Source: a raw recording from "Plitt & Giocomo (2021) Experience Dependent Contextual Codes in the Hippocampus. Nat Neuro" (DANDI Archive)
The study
Head-fixed mice run virtual linear tracks whose appearance can be blended between two extremes (morph 0 and morph 1) during two-photon imaging of hippocampal CA1. 'Rare morph' mice were trained largely on the extremes and 'frequent morph' mice on all blends equally; the authors ask how prior experience shapes the way CA1 represents position and context.

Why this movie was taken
It is one of many recordings in the collection, not chosen for what it shows. Awake male rare-morph mouse, CaMKII-cre, GCaMP6f in excitatory neurons (AV1-type FLEX virus, AAV1-CAG-FLEX), CA1 pyramidal layer; brighter means calcium rises. Left: fluorescence. Right: same field, rise above each pixel's median in this clip divided by local noise; fine speckle is noise. Clip 0 to 44.95 s, 140 frames, about 0.32 s each (5 raw frames averaged, 2x2 binned, rigidly aligned, smoothed over neighbouring frames), so fast events are blurred and steady brightness vanishes at right. Scale not recorded; view may be rotated or mirrored. Laps: 43 (morph 1) 2.8-16.3 s; 44 (morph 0) 22.4-32.5 s; 45 (morph 0) from 40.1 s past the end. Reward 44.4 s (265 cm). Licking 28.5-30.3, 36.2-36.3, 44.3-44.9 s. Mean speed 5 cm/s at 8-10 s, up to 75 cm/s at 20-22 s.

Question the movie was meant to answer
Which cells in the field become active, when, and does this differ with track position, track version, running or the time between laps?

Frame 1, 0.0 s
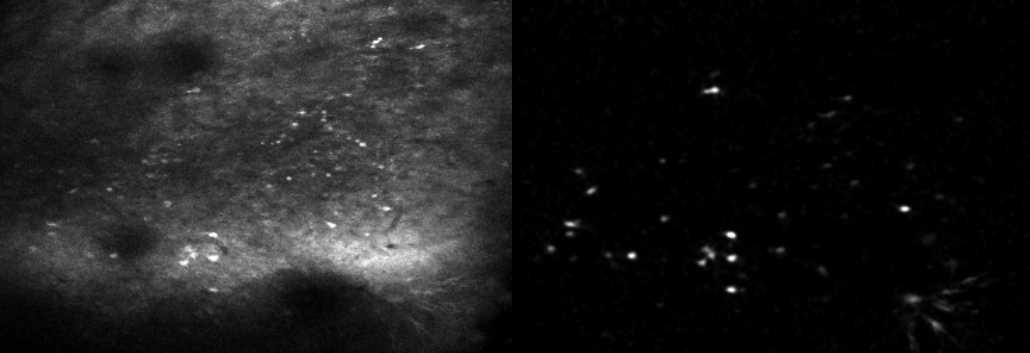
Hippocampal CA1 pyramidal neurons are being filmed in an awake mouse, with GCaMP6f reporting the calcium that enters when they fire, especially in bursts. Entorhinal and CA3 inputs drive these cells while local interneurons restrain them, so at any moment only a small subset is active. In other CA1 work, many of them are place cells that fire at particular positions and may change or lose their fields when the context changes. This clip asks whether different cells are recruited along a morph 1 lap, two morph 0 laps and the intervals between.

Right now the mouse is between laps but running, at about 49 cm/s over the first 2 s, and the network is not silent. A few dozen compact spots, probably somata, are above their own medians while most of the field stays at baseline, including a tight group with several strongly active members. Near the edge of the tissue, processes radiating from one bright centre are also raised, probably a neuron whose calcium signal extends into its dendrites; an astrocyte is less likely given the CaMKII-cre targeting. Other small bodies are bright in raw fluorescence but weak or absent in the normalized view, so their brightness is mostly steady rather than a current calcium rise. The activity cannot depend on a position along the visible track, but one frame cannot say whether running, time or place between laps drives it.

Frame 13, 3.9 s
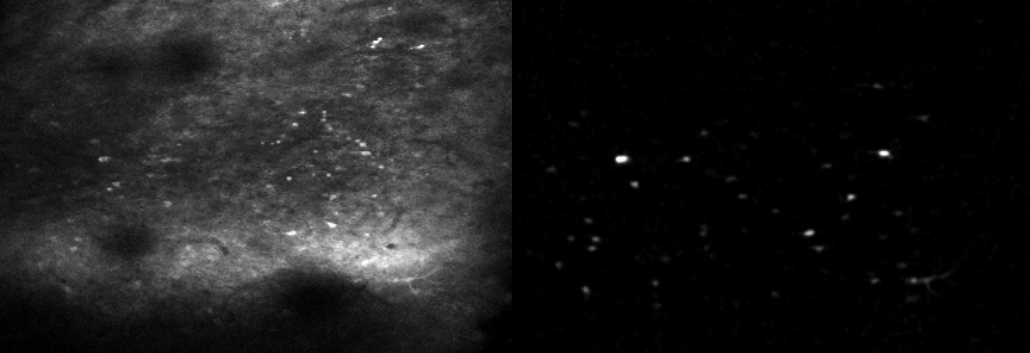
The active ensemble turns over as the mouse passes from the interval between laps into the start of the morph 1 lap. Most cells raised at first lose their calcium signal within about 2 s, and the neuron with radiating dendrites fades too, probably as firing stops and GCaMP6f decays. The tight group does not switch off together: one member, weaker at first, peaks near 2.6 s after its neighbours have dimmed, so these neighbours do not fire as one unit.

Around lap onset the field is comparatively quiet. By 3.9 s, about 50 cm along the track, a different scattered set is active, including two strongly raised cells of which one was silent and the other only weak at 3.2 s. Another thin branching process, probably a dendrite, lights up near the tissue edge, away from the first radiating neuron. Mean speed stays near 50 cm/s before and after lap onset, so a change in running is unlikely to cause the switch. Such abrupt recruitment suits place cells with fields early on the track, but the scene's appearance could also drive it; one lap start cannot separate these.

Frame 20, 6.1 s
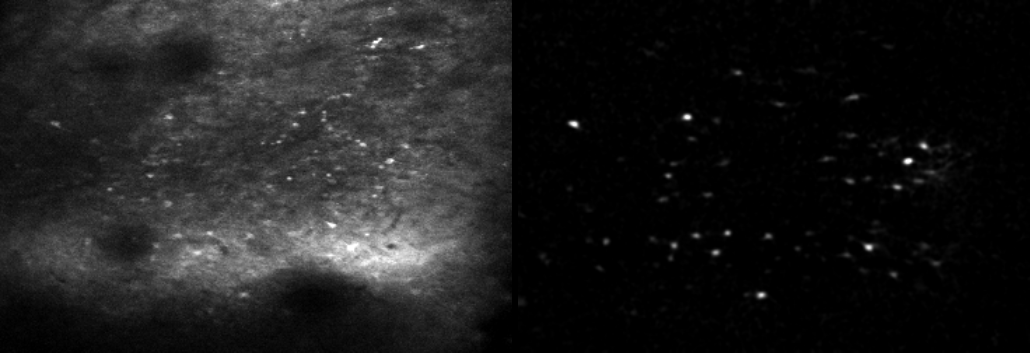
CA1 activity passes from one set of cells to another as the mouse runs from about 50 to 190 cm on the morph 1 lap. The brightest neuron at 3.9 s stays high until 4.9 s, is at about half by 5.2 s and near baseline by 5.8 s. A cell with a trailing process, probably a dendrite, ignites at 4.2 s, peaks by about 4.5 s, then fades. A second set, including another cell with a short process, is up by 5.2 s, and by 6.1 s a neuron barely visible at 5.8 s is among the strongest.

These staggered transients, roughly 1 to 2 s long, suit place cells with successive fields, and the cells are scattered, as expected if CA1 firing positions are not laid out topographically [PMC12933062]. At a mean of about 61 cm/s, position and elapsed time advance together here, so time could also order them, and a single pass cannot decide.

Beside the newest active cell, a fine branching mesh appears at 6.1 s, perhaps its dendrites, though a small focal shift could also expose such processes.

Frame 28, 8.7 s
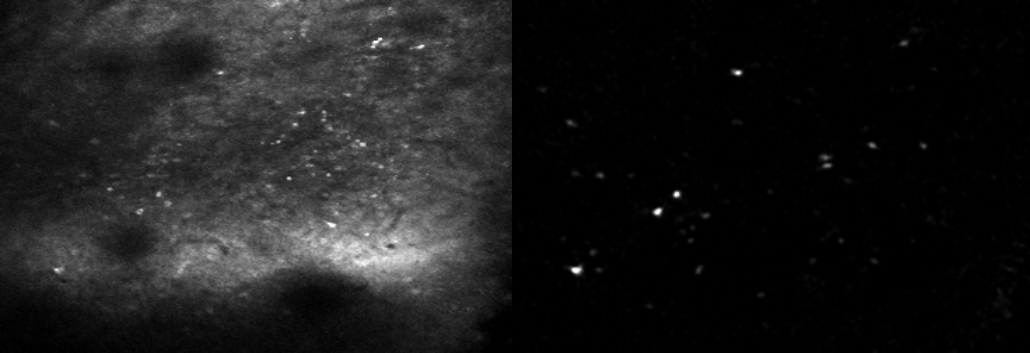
CA1 shifts from broad, staggered recruitment to a sparse active set, as the mouse slows to a mean of about 5 cm/s in the 8-10 s window. The strongest neuron at 6.1 s is fading by 7.1 s, while its close neighbour, only moderately raised at first, is bright from 6.5 to 7.8 s and nearly down by 8.4 s. Many scattered cells are active at 7.1-7.4 s, and most have faded by 8.4 s. A slow mouse crosses fewer place fields per second, and in other work running also raises CA1 firing, so either could explain the quieting.

The network is not silent, though: one neuron switches on by 8.4 s, and three more brighten sharply at 8.7 s. They may have fields where the mouse slows, or fire with slowing itself.

The fine mesh noted earlier more likely belongs to the later neighbour, since a thin process extends from that cell at 7.1 s. The mesh fades before the soma, fitting faster calcium clearance in thin dendrites, though a focal shift remains possible.

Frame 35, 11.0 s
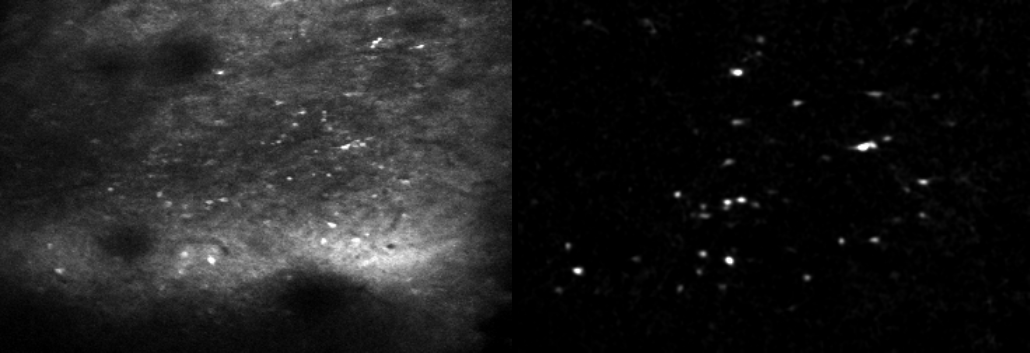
CA1 replaces its sparse slow-running ensemble, then recruits cells more broadly as the mouse moves off again. Two neighbours that brightened at 8.7 s fade by 9.7 s. A side-by-side pair and a cell nearer the bright tissue band rise by 9.4 s, dip slightly near 10.0 s and are stronger at 11.0 s; far from them, a neuron silent at 9.1 s is briefly the strongest of all at 10.0 s. The longer plateaus outlast many earlier transients, and their two-step shape suggests repeated firing; the mouse covers only about 14 cm between 8 and 10 s, so it lingers in each place field, though tuning to low speed is also possible.

From 10.3 s many scattered cells join, including two touching bodies, or one elongated cell, with a trailing process that is probably a dendrite. Mean speed rises from about 5 cm/s at 8-10 s to 30 cm/s at 10-12 s, so the mouse crosses more fields, and running itself may add drive. Fine speckle also increases at 11.0 s, so slight tissue movement may add to the weaker signals.

One neuron bright at 8.7 s falls near baseline by 9.4 s and is strong again by 10.7 s. It may be bursting twice within one field, since the mouse advances only about 30 cm in that time, or have two fields.

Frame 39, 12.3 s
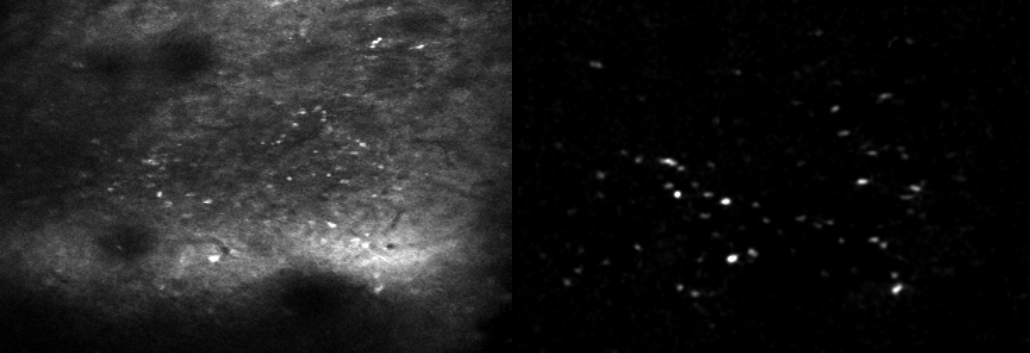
CA1 hands activity to a new set of neurons as the morph 1 lap continues, with the mouse moving at about 30 cm/s, half its early-lap speed. The population changes more slowly than early in the lap: activity patterns 1 s apart resemble each other more (correlation about 0.54, against 0.41 at 3-6 s), as place fields crossed at a lower speed would predict. The touching bodies fade steadily from 11.0 s to almost baseline by 12.0 s, and their trailing process dims first, as a thin dendrite clearing calcium quickly would.

Near neighbours take turns: one cell of the side-by-side pair is almost gone by 11.6 s, when the cell just beside it peaks, while its partner stays raised. By the tissue edge, one cell peaks near 11.6 s before an adjacent one ignites at 12.0 s and is strong at 12.3 s. This order would suit closely spaced place fields, though passing time remains possible.

A few neurons stay high, probably through repeated firing. The cell nearer the bright band dips near 11.3 s and strengthens again, so it probably fired a second burst. Speckle is lower than at 11.0 s, so the many weak spots at 12.3 s are more likely real small calcium rises than movement.

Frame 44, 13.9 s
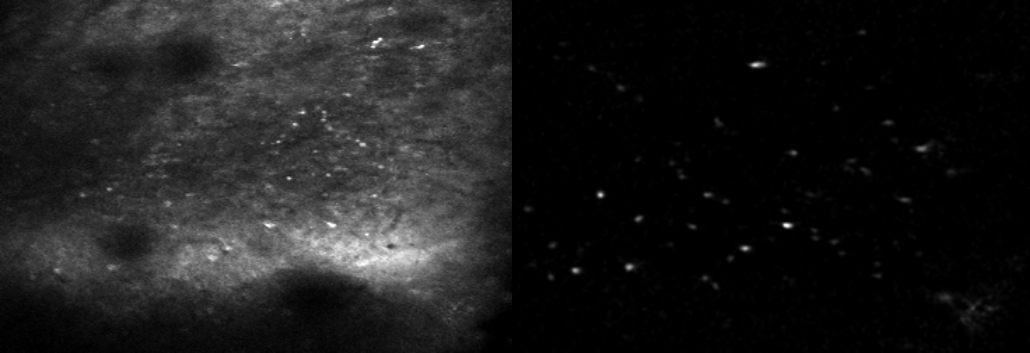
CA1 recruits its widest set of this stretch at about 12.6-12.9 s, then thins out as those cells fall silent faster than new ones join. The neuron by the tissue edge that was strong at 12.3 s is gone by 13.3 s. The large bright cell near the bright band decays over about 1.3 s, as GCaMP6f would after firing stops, and a close neighbour outlasts it.

Among the clustered cells, one is almost down by 12.9 s as another nearby reaches its peak, which then fades by 13.9 s. Two new neurons ignite around 13.6 s and are strong at 13.9 s. This sequence again suits successive place fields, now between about 350 and 410 cm on the morph 1 lap. The mouse averages about 30 cm/s here, as it did over the preceding 2 s, so a marked slowing is not a good explanation for the thinning.

At the far tissue corner, a radiating, branching arbor brightens gradually from 12.9 s without a dominant bright soma. It is probably a dendritic tree with a calcium rise; its slow build would also suit an astrocyte, though the targeting argues against that, or a small focal shift.

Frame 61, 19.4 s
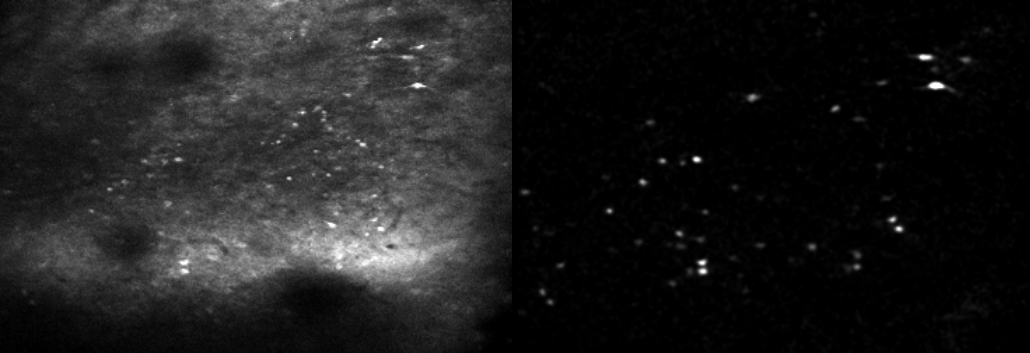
CA1 keeps handing activity between cells as the morph 1 lap ends at 16.3 s, so leaving the track neither silences the population nor holds one ensemble active. Several late-lap neurons fire at 14.9-15.8 s and fade. Just after the lap, a cell with a trailing process, probably a dendrite, is raised, strongest at 17.1 s; it is gone by 18.4 s as another neuron, strongest at 17.5 s, remains bright before fading.

Activity is sparser at 17.5-18.4 s, then broadens by 19.4 s. In one touching pair, the first body rises alone from 17.5 s and the second joins only at 18.4 s before both peak near 19.1 s, so they are probably separate cells that later share a drive. The mouse accelerates from a mean of 40 cm/s at 16-18 s to 70 cm/s at 18-20 s, which might recruit this broader set.

One neuron is strong at 14.9 s, late on the track, nearly silent by 18.4 s, and strongest with its processes at 19.4 s. Firing both on and off the track argues against a single track position driving it.

The corner arbor largely fades by 14.6 s, within 2 s of first appearing; a separate fine mesh nearer the bright band comes and goes at 14.9-15.5 s. Such brevity favours dendritic transients over slow astrocyte signalling, though focal shifts remain possible.

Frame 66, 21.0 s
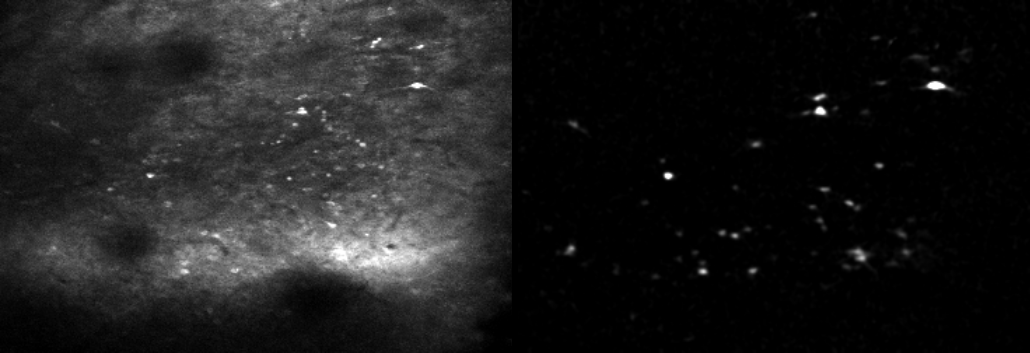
CA1 swaps much of its ensemble within about 1 s while the mouse is between laps and already running fast, at means of 70 cm/s at 18-20 s and 75 cm/s at 20-22 s. Most cells raised at 19.4 s are near baseline by 20.4 s. One neuron peaks near 19.7 s as a cell almost touching it is still silent; that neighbour is strong by 20.4 s and stays high. Two close bodies, one with a side process that is probably a dendrite, ignite at 20.4 s and are among the strongest by 20.7 s.

Fast running therefore does not simply raise everyone, and because mean speed changes so little, speed alone is unlikely to set which cells join and which drop out. Time since the lap, distance run or place between laps could order them. The neuron with processes stays bright throughout, probably through repeated firing.

In the stacked pair near the bright band, one body fades by 20.4 s while its partner persists, so they are probably separate cells. By 21.0 s, branching processes brighten along that band; dendritic calcium is plausible, but running could also shift the focal plane.

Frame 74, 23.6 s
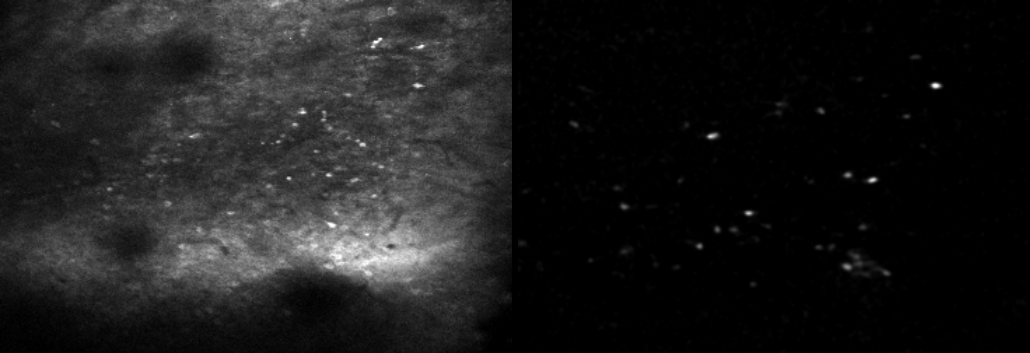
CA1 lets its between-lap ensemble fade and falls comparatively quiet at the start of the morph 0 lap (22.4 s), then recruits a new set once on the track. The lull resembles, more weakly, the one around the morph 1 lap start. Mean speed is nearly constant (75 cm/s at 20-22 s, 73 cm/s at 22-24 s), so a marked speed change is an unlikely cause, but two laps cannot tie the lull to the track boundary. Most scattered cells raised at 21.3 s are weak by 22.0 s, and one of the strongest declines more gradually through 23.3 s, as its GCaMP6f signal decays.

Two neurons bridge the transition, strongest around 22.3-22.6 s and largely down by 23.3 s. Two other cells are then bright, and a neighbour of one joins by 23.6 s, at about 90 cm; they may have fields early on the track. None of the cells strong at 23.6 s was active at this position on the morph 1 lap, so a different set now occupies the same stretch.

The neuron with processes loses its dendritic signal by 22.0 s, while its soma stays high and slowly weakens. Its activity spans lap onset, further evidence against one track position driving it.

Branches along the bright band fade, then a mesh reappears at 23.6 s: dendritic calcium or focal shift.

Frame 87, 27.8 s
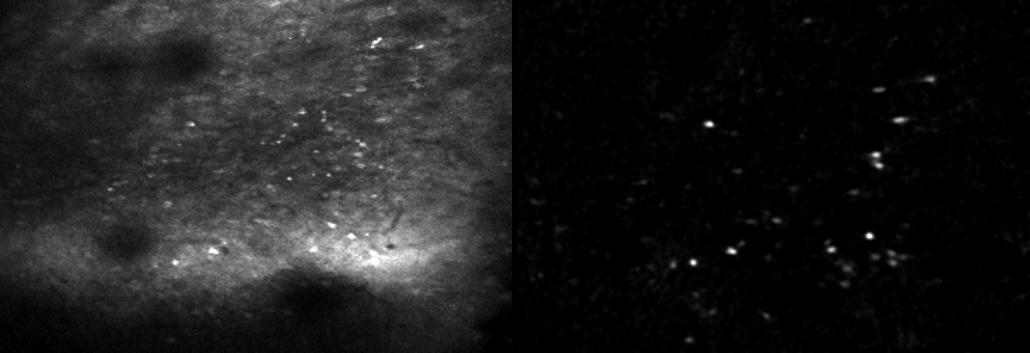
CA1 carries its morph 0 lap activity through successive small ensembles, with a concentrated episode along the bright band, as the mouse runs from about 90 to 320 cm. The mesh seen at 23.6 s intensifies by 24.3 s around strong compact bodies; these fade to a trace by 25.9 s as a body immediately beside them, weak until 24.9 s, becomes strong and holds until 26.5 s. Such local, staggered brightening favours dendritic and somatic calcium in adjacent neurons over a whole-field focal shift.

Several neurons, one with a process, are strong at 25.9 s and much weaker by 26.5 s. Two close neighbours are then strong at 27.2 s, but only one stays bright at 27.8 s, when a stacked pair elsewhere also lights up; neighbours still do not act as one unit. Successive place fields would suit this order, as would the gradual slowing (means of 54, then 39 cm/s).

Near the corner that lit up late in the morph 1 lap, a fine arbor appears from 24.9 to 26.2 s, but its branches follow a different pattern, so it is probably another cell's dendrites; its brevity argues against an astrocyte. None of the cells strongest at 24.3, 25.9 or 27.2 s was active at the same positions on the morph 1 lap. That suits context-specific firing, though one lap of each version cannot exclude ordinary lap-to-lap variation.

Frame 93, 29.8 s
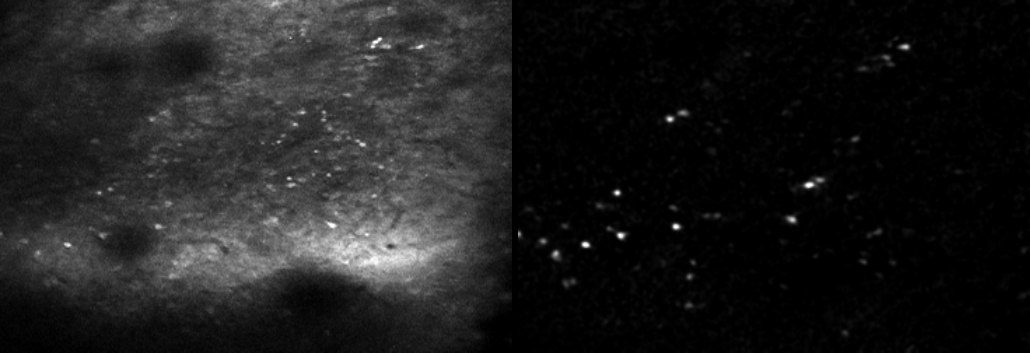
CA1 replaces most of its active ensemble as the mouse begins licking (28.5-30.3 s) on the morph 0 lap. The stacked pair and several cells along the bright band are strong at 28.1 s and weak by 28.8-29.1 s, so activity becomes sparse before a new set, many of its members toward the opposite end of that band, builds by 29.8 s. Licking might reflect reward expectation, and in other work some CA1 cells fire near reward sites; no reward is listed for this lap, and place fields or a speed change could equally drive the switch.

One neuron ignites by 28.5 s, stays strong through 29.1 s and fades as an adjacent cell rises at 29.4-29.8 s, another handover between neighbours. Elsewhere two touching bodies rise together from 29.1 s, but one dims by 29.8 s while the other stays bright, so they are probably separate cells. Lick-related movement is unlikely to produce such staggered, cell-by-cell changes.

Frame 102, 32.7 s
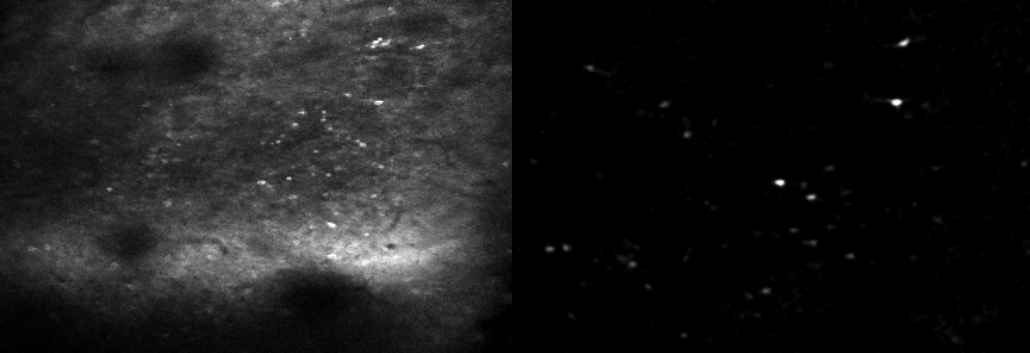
CA1 lets the ensemble active during licking fade and passes activity through several small groups as the morph 0 lap ends at 32.5 s. Most cells along the bright band dim between 29.8 and 31.0 s, around when licking stops (30.3 s); lick-related firing or passing place fields could both explain this. Two neurons not prominent at 29.8 s are strong from 30.4 to 31.0 s, outlasting the licking, so licking alone is unlikely to drive them. In one, the trailing process, probably a dendrite, recedes while the soma stays bright, as faster dendritic calcium clearance predicts.

Both are largely silent by 31.7 s, when a small new set is up, and most of that set fades by 32.3 s. A neuron with a fine process is already well raised at 32.3 s and strong at 32.7 s, so the track's disappearance cannot have triggered it; late-track position, speed or approach to the end could. A second cell, only a trace at 32.3 s, is also strong at 32.7 s, but that trace could be the temporal smoothing spreading a rise that began at the lap's end, so leaving the track might have triggered this one.

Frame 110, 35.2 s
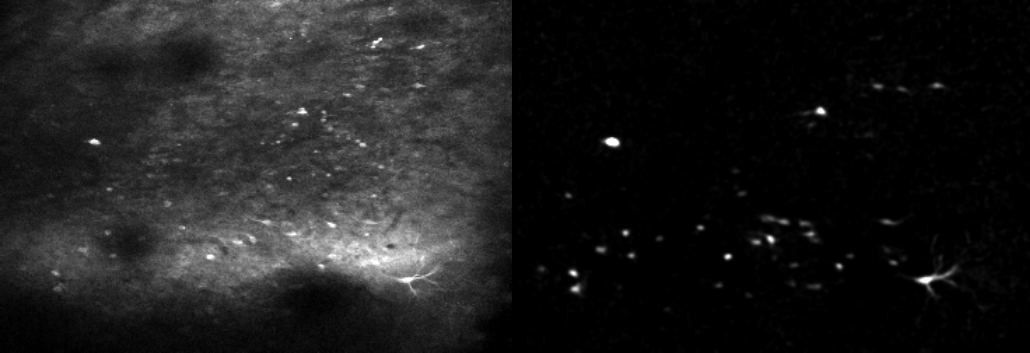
CA1 retires its end-of-lap ensemble within about 1 s of leaving the track, then recruits a broadening set during the interval between laps. The two neurons strong at 32.7 s hold until 33.0 s and largely fade by 33.6 s, consistent with late-lap drive ending.

One neuron brightens by 33.6 s, dips, then returns stronger from 34.9 s, probably firing two bursts. Another active at 34.0-34.3 s fades as its close neighbour, with a trailing process, rises, so handovers between neighbours continue off the track.

At the tissue edge, a neuron's branching processes appear by 33.6 s, and its soma and dendrites are strongest at 35.2 s after a dip. It is not the radiating cell active before the first lap: their cell bodies lie apart and their branches do not overlap. Its branches do match the thin process that lit up at 3.9 s, early on the morph 1 lap, so it is probably that cell and is not restricted to the intervals. Elongated signals along the bright band join together at 34.9-35.2 s; a slight focal shift may contribute, but cannot explain the arbor's earlier rise.

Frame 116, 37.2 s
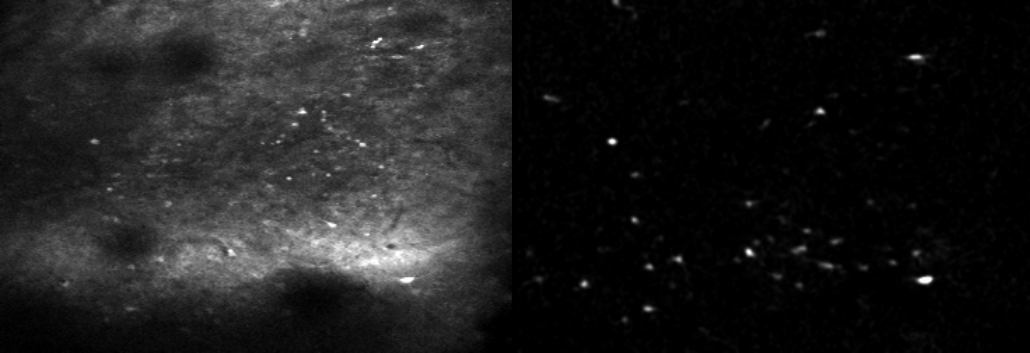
CA1 lets the between-lap ensemble wane and replaces it with a weaker, more scattered set, as the mouse speeds up from a mean of 34 cm/s at 34-36 s to 73 cm/s at 36-38 s. Most cells along the bright band dim from 35.6 s and are faint by 36.5 s, as other small bodies appear there at 36.5-37.2 s. An elongated neuron far from the band also rises from a trace at 36.5 s to strong at 37.2 s. Acceleration might contribute to this exchange, but it raises some cells while others drop. The brief lick (36.2-36.3 s) follows the start of the fading, so it cannot have triggered it; whether it relates to the new recruits is unclear.

The radiating neuron holds calcium throughout its arbor until 35.9 s. Its finest branches then fade by 36.2 s, the thicker stems are nearly gone by 36.9 s, and the soma stays bright. Thin dendrites, with more membrane per volume, probably clear calcium faster after bursting, though a slight focal shift could help hide them.

Two other strong neurons weaken gradually over more than 1 s, consistent with reduced firing and GCaMP6f decay.

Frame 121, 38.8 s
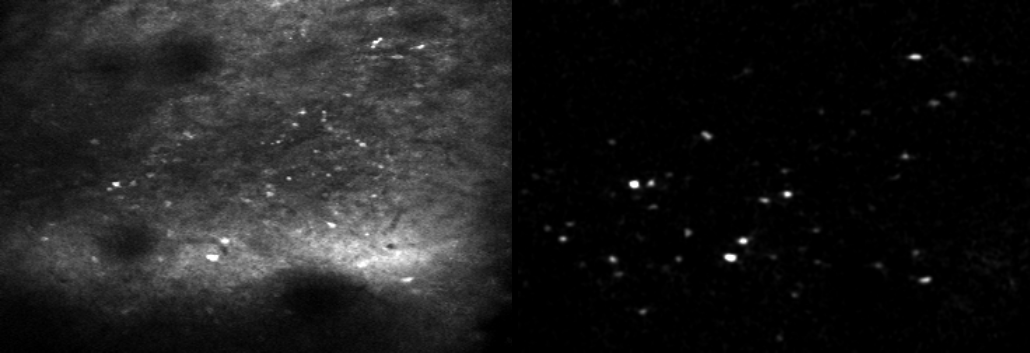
CA1 turns over much of its ensemble again while the mouse is still between laps, before the next morph 0 lap (40.1 s), so changing position on a visible track is not required. Cells along the bright band are most numerous around 37.8 s, then mostly fade by 38.8 s. There, one neuron is half raised at 37.8 s, very strong by 38.2 s and stays high, probably through repeated firing, while its close neighbour joins from 38.5 s.

Away from the band, one cell peaks at 37.8-38.2 s and drops as an adjacent one takes over by 38.5 s. Another neuron ignites at 38.5 s, and a cell beside it follows at 38.8 s. These staggered onsets argue against focal movement and suggest separate drive to neighbours. The mouse runs steadily fast (means of 73, then 68 cm/s), so changing speed is a poor explanation; time since the lap or distance run could order them.

The elongated neuron stays strong throughout, outlasting this turnover.

